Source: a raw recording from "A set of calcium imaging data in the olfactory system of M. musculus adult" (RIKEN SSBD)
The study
The authors use in vivo two-photon GCaMP imaging in adult mice to record olfactory sensory neurons, their axon terminals in olfactory bulb glomeruli, and mitral/tufted cells, comparing activity during nasal airflow and during odors.

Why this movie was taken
It is one of a series of repeated trials at several airflow rates (at least 50, 200 and 300, probably mL/min) in the same field, posterior4. This is rate 300, trial 2. GCaMP (variant not recorded; brighter when calcium rises) reports mitral/tufted cell dendrites in glomeruli. Both panels show the same 509 x 509 µm field, 1.99 µm per pixel. Left: fluorescence in gray, fixed contrast. Right: dF/F against the mean of 0-9 s, blurred: black no change, red +30%, yellow +80%, white +150% or more, blue -25%, cyan -50%. There are 104 frames, 0.429 s apart (3-frame running mean), covering 0.0-44.2 s of 45 s. Airflow times were not recorded; onset at about 13 s is inferred from signals in sampled trials, and the end is unknown. No motion or bleaching correction; single sniffs are not resolved, and fast flicker may be aliasing.

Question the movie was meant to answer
Does fluorescence in the glomeruli change during nasal airflow and, if so, where, when and in which direction?

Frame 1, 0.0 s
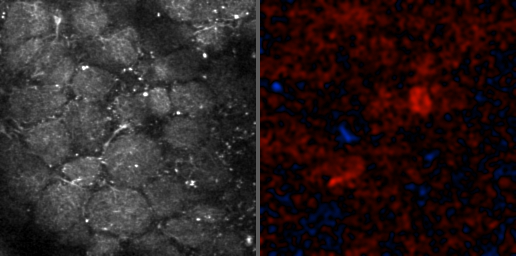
Each rounded territory is a glomerulus, a ball of neuropil where the axons of olfactory sensory neurons expressing one odorant receptor converge on the apical dendrites of mitral and tufted cells. GCaMP reports calcium in those dendrites, so the glomeruli appear as finely textured discs about 45-125 µm across, separated by darker borders where unlabelled periglomerular cells and glia probably lie. The brighter strands running along and between them are probably dendritic trunks.

Sensory axons excite these dendrites with glutamate, while local interneurons inhibit them and shape their output. Other work shows that many olfactory sensory neurons also respond to the mechanical force of airflow, so air without added odor can drive the bulb [PMC13116878]. The trial asks which glomeruli are excited, which are suppressed and which ignore the flow.

For now the network is in its pre-airflow state, and it is not silent. Much of the field sits a few percent above its baseline mean. One small glomerulus stands about 20% above it and another about 10%, with an adjoining process brighter still, while one narrow patch lies below. With airflow expected only at about 13 s, the local differences probably reflect spontaneous or breathing-related activity, although slight movement could produce the narrow ones.

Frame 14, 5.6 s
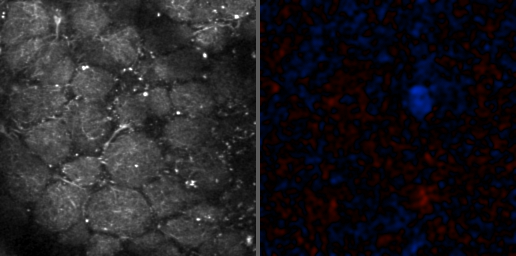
The mitral/tufted dendrites are still fluctuating on their own before the expected airflow, and the clearest change is calcium falling in the small glomerulus that began high. It drops from about 20% above its mean to near that mean by about 2.6 s, then to roughly 10-15% below it by 5.6 s. The whole ball of neuropil dims within an unchanged outline, which favors a real calcium decline over movement. Its larger neighbor dips only briefly, around 3.9-4.7 s, so the two are not locked together.

The decline over seconds probably reflects waning spontaneous or breathing-driven sensory input, with GCaMP decay smoothing it. Local inhibition could contribute, but a value below the mean does not prove it, because this glomerulus's early high activity raised its own reference.

The weak elevation across the field also fades within about 2 s. Repeat trials open with the same shared fade, so it probably belongs to the start of imaging, such as fast bleaching or settling focus, rather than to sensory input.

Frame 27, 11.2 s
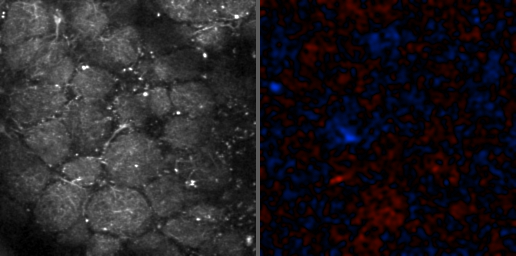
The mitral/tufted dendrites are still in their spontaneous regime, with different glomeruli rising and falling at different times and no coordinated response that would suggest airflow has begun. The small glomerulus that had fallen below its mean climbs most of the way back by 6.4 s, faster than it declined. Such quick reversal within a fixed outline argues against bleaching and suggests that excitatory input, or release from inhibition, briefly restored calcium entry.

Two separate glomeruli in the lower field rise weakly at 6.4 s, by a little under 10%. One fades sooner than the other, and the large glomerulus between them is slightly elevated around 7.3-8.6 s and again at 11.2 s. This staggered timing probably reflects input local to each glomerulus, although breathing sampled this slowly could also appear staggered.

From about 9 s, one edge of a central glomerulus stays dimmer as its bright strand fades, and by 10.3 s a strand beside a nearby glomerulus brightens. The same opposite pair was present in the opening frame, so the tissue has more likely returned to a slightly different focal plane than changed its dendritic calcium.

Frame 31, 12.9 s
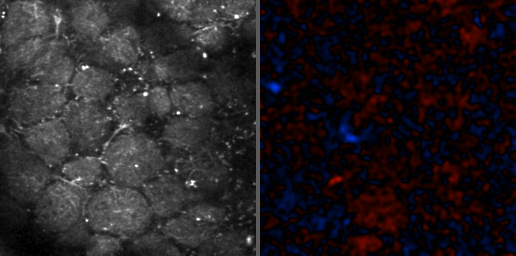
The mitral/tufted dendrites have probably not yet shown a clear airflow response, although a few glomeruli edge upward just before the expected onset. The glomerulus at the lower margin of the field rises by 12.0 s and stays a little under 10% above its mean, while its large neighbor above holds the mild elevation of about 5% it already had. A small glomerulus near the upper strands climbs from about 12.4 s to a similar level. A weaker rise around a small glomerulus right of center is strongest at 12.4 s and then spreads out and softens.

These changes could be the first recruitment by airflow, since the running mean can blur a response into an earlier frame, but they are no larger than earlier spontaneous rises and begin at different times. An upper glomerulus recovers from its slight dip, while parts of the lower-left neuropil fall weakly, so there is no common direction yet.

The paired narrow changes along the two dendritic strands persist almost unaltered, which favors a lasting small focus shift over transient calcium signals.

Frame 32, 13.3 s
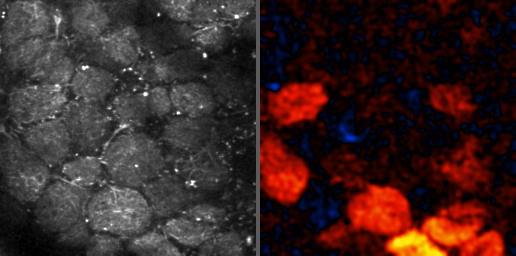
The airflow response has very probably begun: a subset of glomeruli is excited almost together, within one frame interval. A glomerulus at the lower margin jumps to roughly 70% above its mean. Its neighbors on one side, the large lower glomerulus and two at the left reach about 20-35%, with weaker rises in one right of center and another below it. Each increase fills a whole glomerulus and stops at its border, as expected if sensory axons carrying one receptor type drive their shared mitral/tufted dendrites. A process entering the large glomerulus brightens too, suggesting calcium rises in a dendritic trunk.

Adjacent glomeruli barely change, so receptor-specific input strength probably selects the responders, possibly sharpened by inhibition. The weak dip between two excited glomeruli was already present, so it is not clear new suppression.

The small lower-margin glomerulus that rose by 12.0 s stays just as weakly raised and does not join the jump, so its rise was probably spontaneous rather than early recruitment. Frame averaging may still understate the new response.

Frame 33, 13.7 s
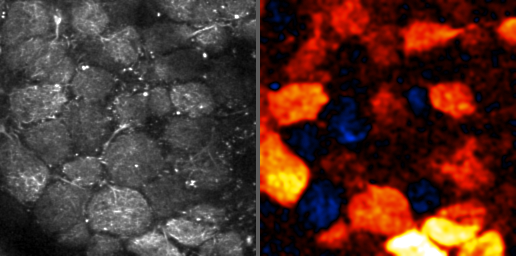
The airflow response is now splitting the mitral/tufted population in two, with excitation growing and spreading while other glomeruli begin to be suppressed. The leading lower-margin glomerulus roughly doubles its rise to about 150%, its two strongest neighbors reach about 75-80%, and the left-edge glomerulus about 60%. The large lower glomerulus gains less, to about 40%, so the responders differ in gain or time course.

A second group near the upper margin, flat at 13.3 s, reaches roughly 25-45%. One of these lights up along its tapering process, probably a dendritic trunk. Their delay could reflect slower or weaker sensory input, or later spread of excitation within the bulb.

About five glomeruli fall by some 3-7%, several beside strongly excited ones. The earlier doubt about new suppression now weakens: shallow as they are, the dips fill whole glomeruli, too synchronously for drift or bleaching. Periglomerular and short-axon cells driven by the active glomeruli probably inhibit these dendrites, cutting their ongoing calcium entry, although reduced sensory input remains possible.

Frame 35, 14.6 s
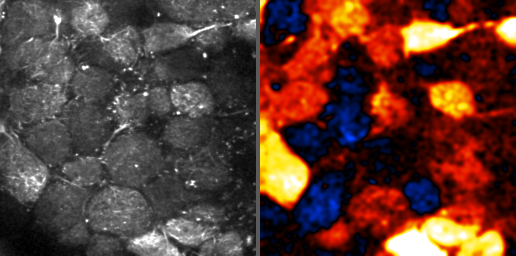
The responding mitral/tufted dendrites are separating by time course: those in the late upper group are still gaining calcium while two early responders already lose it. The tapering glomerulus climbs from about 40% above its mean to 130%, one at the adjacent field edge from about 45% to 135%, and the process between them brightens. This process is probably a dendritic trunk, but its path does not prove that it joins the two. The leading lower-margin glomerulus rises beyond the display limit to well over 200% and stops climbing by 14.6 s. The large lower glomerulus and a left one hold until 14.2 s, then fall to about 20-35%, whereas the left-edge glomerulus rises to about 95%.

Because neighbors diverge, a global change in airflow or focus cannot explain this. The early decline probably reflects adapting sensory input or growing inhibition of axon terminals and dendrites, although slowly sampled breathing could contribute.

Suppression also varies in timing: an upper-left corner glomerulus now dips as a whole, the central dip extends upward, the lower-left one deepens past 10%, and the small glomerulus beside an excited one returns to near baseline.

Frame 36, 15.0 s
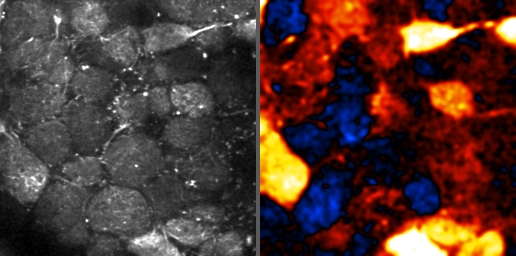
The airflow response is past its peak in most excited glomeruli, and the loss is steeper the weaker the response. The left glomerulus falls from about 35% above its mean to roughly 10%, leaving a few narrow strands raised, and the large lower one halves to about 10%. An upper glomerulus drops from about 60% to 40%, one lower-margin neighbor of the leader from 95% to about 65%, and the one right of center from about 70% to 55%. The left-edge glomerulus slips only from about 95% to 85%. The leading glomerulus, still beyond the display limit, has also begun a gentle decline, while the tapering glomerulus alone holds, near 135%.

Weak sensory input probably adapts or is overtaken by local inhibition sooner, whereas strong input keeps driving its dendrites. Slow GCaMP decay could also prolong the large signals, and a breathing-linked fluctuation remains possible.

Suppression persists in the same glomeruli, and a small one beside the leading lower-margin responder begins to dip. This fits continuing inhibition, though withdrawn excitation would look similar.

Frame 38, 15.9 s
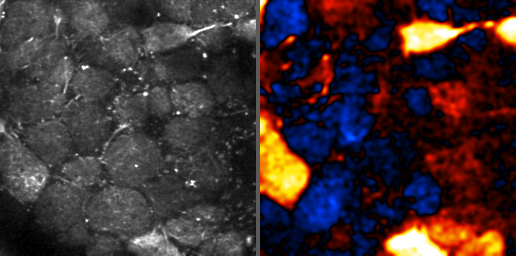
The balance in the bulb is shifting from excitation toward suppression: weak responders have lost nearly all their calcium gain, and dips are appearing in new glomeruli. Across the upper-left neuropil, dendrites fall steadily from about 10% above their mean to baseline, while the corner glomerulus there, already low, deepens to about 12% below. A small glomerulus beside the excited one right of center starts dipping at 15.4 s and is suppressed as a whole by 15.9 s. That excited neighbor drops from about 55% to 20%, and the lower-margin neighbors of the leading responder also decline. The leading, tapering and left-edge glomeruli lose only about a tenth to a sixth of their rise.

GCaMP decay alone would return dendrites to baseline, so the deepening dips suggest that inhibition driven by the strong glomeruli is outlasting weak input. Reduced spontaneous sensory input, or a slow focus or bleaching drift, could contribute. Narrow strands stay raised while the neuropil around them falls, perhaps from calcium lingering in dendritic trunks, though a focus shift remains plausible.

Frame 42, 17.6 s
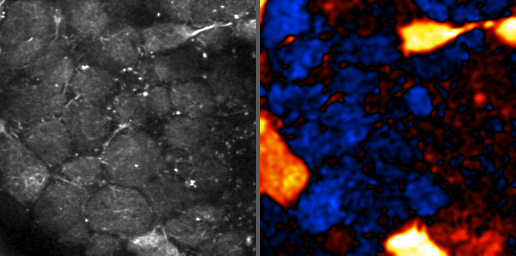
Excitation is now confined to fewer glomeruli, and suppression is widening to cover about a quarter of the field. The left-edge glomerulus, which had held its calcium while weaker responders declined, drops from about 75% above its mean to roughly 50%. Its lower part stays the brightest, as it has since the response peaked. The responder right of center reaches near baseline by about 16.7 s, and the lower-margin neighbors fall to roughly 10-25%, yet the leading and tapering glomeruli stay above 100%. Probably only the strongest sensory input still outweighs adaptation and inhibition.

The small glomerulus right of center deepens to about 15% below its mean, matching the lower-left and upper-left corner glomeruli, while the large central and lower glomeruli drift only slightly below baseline. Widespread weak inhibition or loss of spontaneous input would fit, though slow bleaching or drift could explain the shallowest changes.

The raised upper-left strands mostly fade, along with the neuropil around them. This favors lingering dendritic calcium over the lasting focus shift suggested earlier for these strands.

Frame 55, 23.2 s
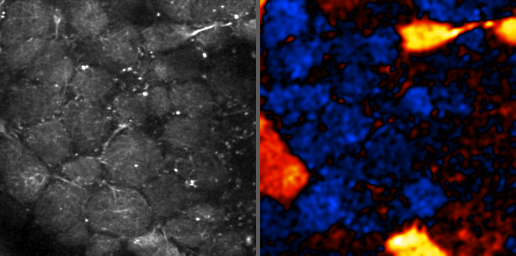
The airflow response has settled into a slow plateau in which the strongest glomeruli stay excited but gradually lose calcium, while the suppressed population stays suppressed. The leading lower-margin glomerulus slips from about 150% above its mean to roughly 95%, the tapering glomerulus from about 105% to 80%, its field-edge partner from 115% to about 80%, and the left-edge one from about 50% to 30%. Each keeps some 65-75% of its earlier rise, so their drive declines at similar relative rates. Over more than five seconds, this is probably too slow for GCaMP decay alone, so the dendrites are probably still receiving sensory drive that adapts.

The lower-margin neighbors fade close to baseline, and the former responder right of center now sits weakly below it. Beside the tapering glomerulus, a neighbor is more evenly suppressed from about 19.3 s.

Suppression elsewhere neither deepens nor clearly relaxes as excitation wanes. Sustained inhibition could explain this, but so could reduced sensory input, and slow bleaching could contribute to the shallowest dips.

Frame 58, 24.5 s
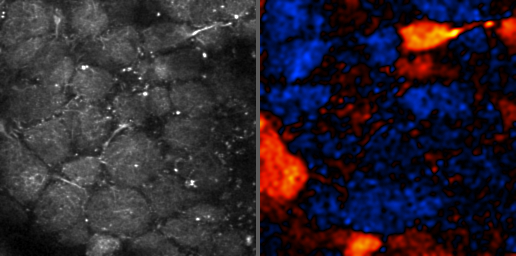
The plateau breaks: the airflow response is being reorganized, probably because the flow has ended, about 10 s after onset, or sensory drive has dropped abruptly. Dendrites in the leading lower-margin glomerulus lose calcium from about 95% to 10% above their mean within 1.3 s, after declining slowly for seconds. This fits lost excitation followed by GCaMP clearance, blurred by frame averaging. The field-edge glomerulus falls by more than half, from about 80% to 35%, and the tapering one more modestly, to about 55%, while the left-edge one holds near 35%, so drive or calcium clearance differs between them.

At the same time, a small glomerulus beside the collapsing leader climbs to roughly 45%, and one beside the tapering glomerulus reaches about 20-25%. These opposite changes look like off-responses, perhaps rebound as inhibition lifts, although delayed sensory input or a breath could also produce them.

Suppression eases in the central-left neuropil and one lower glomerulus, but persists at upper left and spreads weakly over the large lower glomerulus. Strands brighten or fade among them, so a slight focus shift may contribute to the weakest changes.

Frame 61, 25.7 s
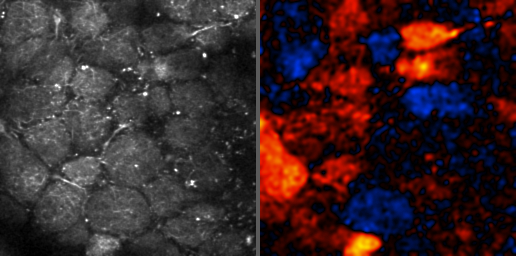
A second set of glomeruli is now being excited as the airflow response fades, which strengthens the off-response reading. The small glomerulus beside the former leader climbs from about 45% to 65% above its mean, and the one beside the tapering glomerulus more than doubles to roughly 50%. Meanwhile the leader slips to about baseline, the tapering one falls to about 45%, and its field-edge partner to about 10%. The left-edge glomerulus still holds, near 35-40%.

Across the central-left neuropil, several glomeruli rise frame by frame to about 10-20%, overshooting baseline. Rebound as inhibition lifts could do this, as could delayed sensory input or a change in breathing. Sharper strands there leave room for a slight focus shift. The recovery of shallow central dips argues against bleaching as their main cause.

Release is selective: the large lower glomerulus and one right of center stay evenly suppressed by about 10%, and while the upper-left corner glomerulus recovers, the one below it stays low. If the leader was inhibiting the large lower glomerulus, another source, perhaps the newly active neighbor, must now maintain it.

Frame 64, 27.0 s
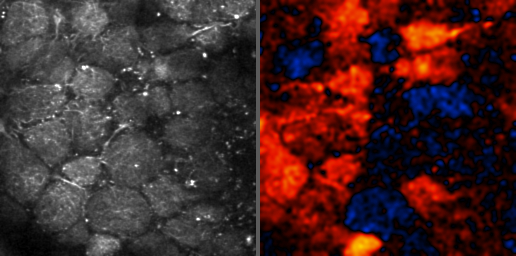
The rise in calcium after the airflow response is spreading in a second, slower wave while the earliest off-responders level off or fade. In the central-left neuropil, the upper glomerulus climbs from about 20% to 33% above its mean and its neighbors more slowly to 10-20%, while the small glomerulus below peaks near 30% at 26.6 s. A glomerulus adjoining the large suppressed lower one joins late, going from about 5% to 20%, mostly by 26.6 s. Meanwhile the small lower-margin glomerulus holds near 60-65%, and the one beside the tapering glomerulus peaks near 55% at 26.2 s, then slips to about 40%.

This staggering suggests that inhibition lifts, or sensory input returns, at different rates between glomeruli. A shared breathing change could contribute, and a slight focus shift could explain the brightened strands along some borders, but not the filling of whole glomeruli.

Suppression shrinks at upper left as surrounding neuropil rises, yet the large lower glomerulus and the one right of center stay low. The large central one is back within a few percent of baseline. Lasting inhibition, perhaps maintained by newly active neighbors, or reduced input could hold the other two there.

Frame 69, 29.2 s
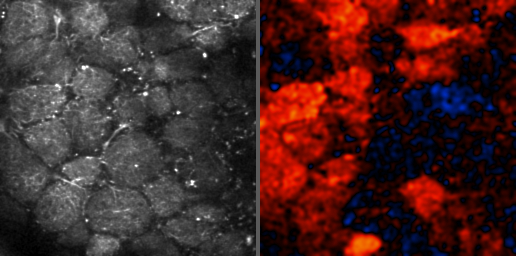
The mitral/tufted dendrites are being released from suppression in one glomerulus after another, while the earliest off-responders lose calcium. One left glomerulus, raised at 27.0 s mainly along its border strands, fills throughout, climbing from about 12% to 27% above its mean by 28.3 s and on to 33% by 29.2 s. Its lower neighbor rises more slowly and less, to about 20%. Whole-glomerulus filling this fast favors renewed excitation or rebound over a focus shift.

The large lower glomerulus recovers gradually from suppression to near baseline, with only patches along its left and lower edge still low. The upper-left dip shrinks and the small upper-central one vanishes, but the glomerulus right of center remains about 10% suppressed. Meanwhile the small lower-margin glomerulus falls from about 60% to 45%, and the one beside the tapering glomerulus also fades.

The lower pair's opposite changes fit the earlier guess that this small neighbor maintained inhibition, but slow recovery of sensory input to the large glomerulus is equally possible. Strands sharpening within it suggest a slight focus shift may contribute.

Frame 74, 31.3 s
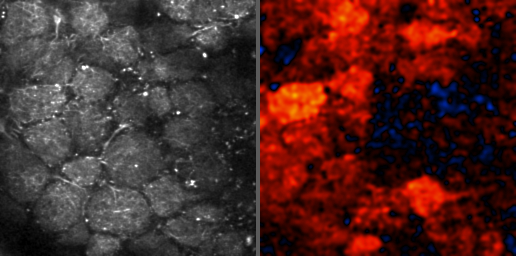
The mitral/tufted population is no longer moving as one after the airflow response, and one glomerulus stands out. The left glomerulus that had filled to about 33% above its mean climbs further, to roughly 45% by 30.9 s, then levels off. Meanwhile the left-edge glomerulus and the small one between it and the large central one lose calcium, each to below 20%. The tapering glomerulus rises briefly to above 40% at 30.0 s and returns to about 33%. A separate sensory input, or stronger release from inhibition, probably drives the late riser, since a breathing change shared by all would not easily raise one and lower its neighbors.

The large lower glomerulus moves from near baseline to about 15% above it, as its small lower-margin neighbor declines from about 45% to 28%. This continued opposition fits waning inhibition between them, though independent inputs could match it. Suppression right of center halves and shrinks to its core, and the upper-left dip nearly clears before a narrow strip returns, too small to distinguish from a slight focus shift.

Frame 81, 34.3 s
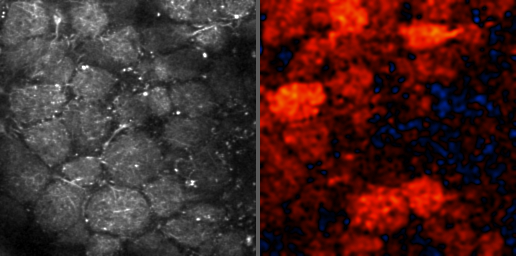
The large lower glomerulus is now clearly excited while most of the left neuropil eases back toward baseline. Its mitral/tufted dendrites continue their climb from about 15% above their mean to 21% by 32.2 s, then more slowly to about 24%, as scattered patches merge across the ball. This is well past release from suppression, so it probably reflects rebound or fresh sensory input.

The order of events weakens the earlier idea that its small lower-margin neighbor was holding it down: that neighbor keeps its calcium near 26% until about 32.6 s while the large one gains most, then falls to about 17% as the large one nearly levels off. Inhibition in the opposite direction is possible, but so are independent inputs. The glomerulus adjoining them barely changes.

The late-rising left glomerulus slips to about 35%, its right-hand neighbor drops from about 30% to 20%, and the lower-left glomerulus falls to within 5% of baseline. A small glomerulus right of center rises briefly to about 10% around 33.5 s, beside one that stays only faintly below baseline, so recovery remains specific to each glomerulus.

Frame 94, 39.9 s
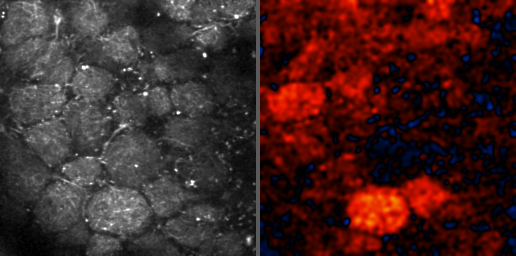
The large lower glomerulus is now the most active in the field: its mitral/tufted dendrites keep gaining calcium, from about 24% to 37% above their mean, mostly after 35.2 s, while most other glomeruli settle. The same slow rise appears in repeat trials at this flow rate, so it is tied to the airflow rather than to a chance breath. Coming roughly 15 s after the probable end of flow, it is hard to explain as simple rebound, so slowly recovering sensory input or a lasting change in inhibition seems more likely. Its adjoining neighbor fades slightly after 36.0 s, so the two are not simply sharing one drive.

The tapering glomerulus and the upper one drop together from about 35% to 20-25% by 35.2 s, then change little, suggesting a brief shared input or breath was lost. The late-rising left glomerulus eases to just under 30%.

The last suppression right of center clears, and that glomerulus stands slightly above its mean by 39.9 s. The large central glomerulus lies only 1-2% below baseline from about 37 s, no more than its fluctuations before airflow, so it cannot be read as new inhibition.

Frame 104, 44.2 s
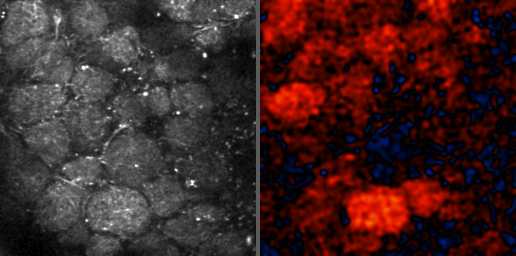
The late activity is levelling off without the field fully returning to baseline. Mitral/tufted dendrites in the large lower glomerulus stop gaining calcium, hold near 37% above their mean, then ease to about 33%. Its adjoining neighbor drifts from about 26% to 22%, and the late-rising left glomerulus holds near 25%. Such persistence so long after the probable end of flow favors continuing sensory drive over slow GCaMP clearance.

Elsewhere, activity fluctuates locally, much as it did before airflow. One upper glomerulus rises by 41.2 s, dims around 43 s and recovers, while the upper-left corner glomerulus brightens only in the last two frames, too late to judge. A band below it strengthens as its flank dips, then both reverse, a paired change that could be a slight focus shift. The large central glomerulus stays within about 2% of baseline.

Overall, airflow evoked excitation in some glomeruli, suppression in others, and delayed rises after its probable end.

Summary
In each glomerulus, sensory axons sharing one receptor excite mitral/tufted dendrites, while local interneurons probably inhibit them. Before airflow, dendritic calcium fluctuated weakly and without coordination. At 13.3 s several glomeruli rose together. By 13.7 s the strongest were 60-150% above their mean, about five others had begun to dip by 3-7%, and an upper group was joining late. The lower-margin leader passed 200% by 14.2 s. Weak and moderate responders soon lost calcium, and by 17.6 s suppression of up to about 15% covered a quarter of the field. The leader and the left-edge and tapering glomeruli outlasted them, declining slowly and in similar proportion to about 23 s, probably through sensory adaptation and inhibition.

Between 23 and 24.5 s the leader collapsed, probably because airflow ended, and previously quiet or suppressed glomeruli began to rise. Staggered recovery followed through 31 s. The large lower glomerulus climbed from about 29 s to 37% near 40 s, and it and a left glomerulus were still raised at 44.2 s, so the network had not fully returned to baseline.

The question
Yes: glomerular fluorescence changes around the inferred airflow, in both directions. Increases fill whole glomeruli at the lower margin, left side and upper margin from 13.3-14.6 s (see 13.7 s). Decreases fill other glomeruli, some directly beside excited ones, and are widespread at 17.6 s. Delayed rises appear from about 24 s (see 29.2 s).

The movie answers partly. Where, when and in which direction are clear for the large changes, but their link to airflow rests on an inferred onset and unknown end. Three repeats at this rate show the same onset, collapse near 24 s and delayed rises, so these are not chance breaths. One trial at rate 50 suggests rate dependence: suppression was weaker and the leader was back at baseline by 20 s. Slow sampling hides sniff coupling, and the shallowest dips could include drift or bleaching.

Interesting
1. The large lower and left glomeruli were excited at 13.7 s, fell slightly below baseline by 17.6 s, and rose again late. In the rate 50 trial both instead stayed excited through the flow and showed no second rise. Stronger flow may recruit inhibition or adaptation that cuts early drive, with drive returning later. The sequence is clear, but the cause is uncertain. Imaging sensory terminals and dendrites together, with and without GABA receptor blockers, would separate these.

2. The glomerulus adjoining the large lower one was suppressed at 17.6 s and raised at 29.2 s, whereas the small lower-margin one mainly responded late. This suggests rebound or off-coding, with moderate confidence. At rate 50 the small one rose at the same time, with little prior suppression and long after its leading neighbor had gone quiet, which favors an offset response over release from that neighbor. Juxtaglomerular neurons show odor-offset responses whose timing follows stimulus duration [PMC3578271]. Varying airflow duration while recording respiration should shift these rises if flow offset triggers them.

3. The tapering glomerulus, its bright process and the field-edge glomerulus rose together and were still active together at 17.6 s, but by 25.7 s the field-edge one was near 10% while the tapering one kept about 45%. They may share part of their tuning, or the process may simply pass nearby, as mature mitral cells usually innervate one glomerulus. Confidence in a connection is low. Volumetric imaging, single-cell filling and odor tuning would test it.

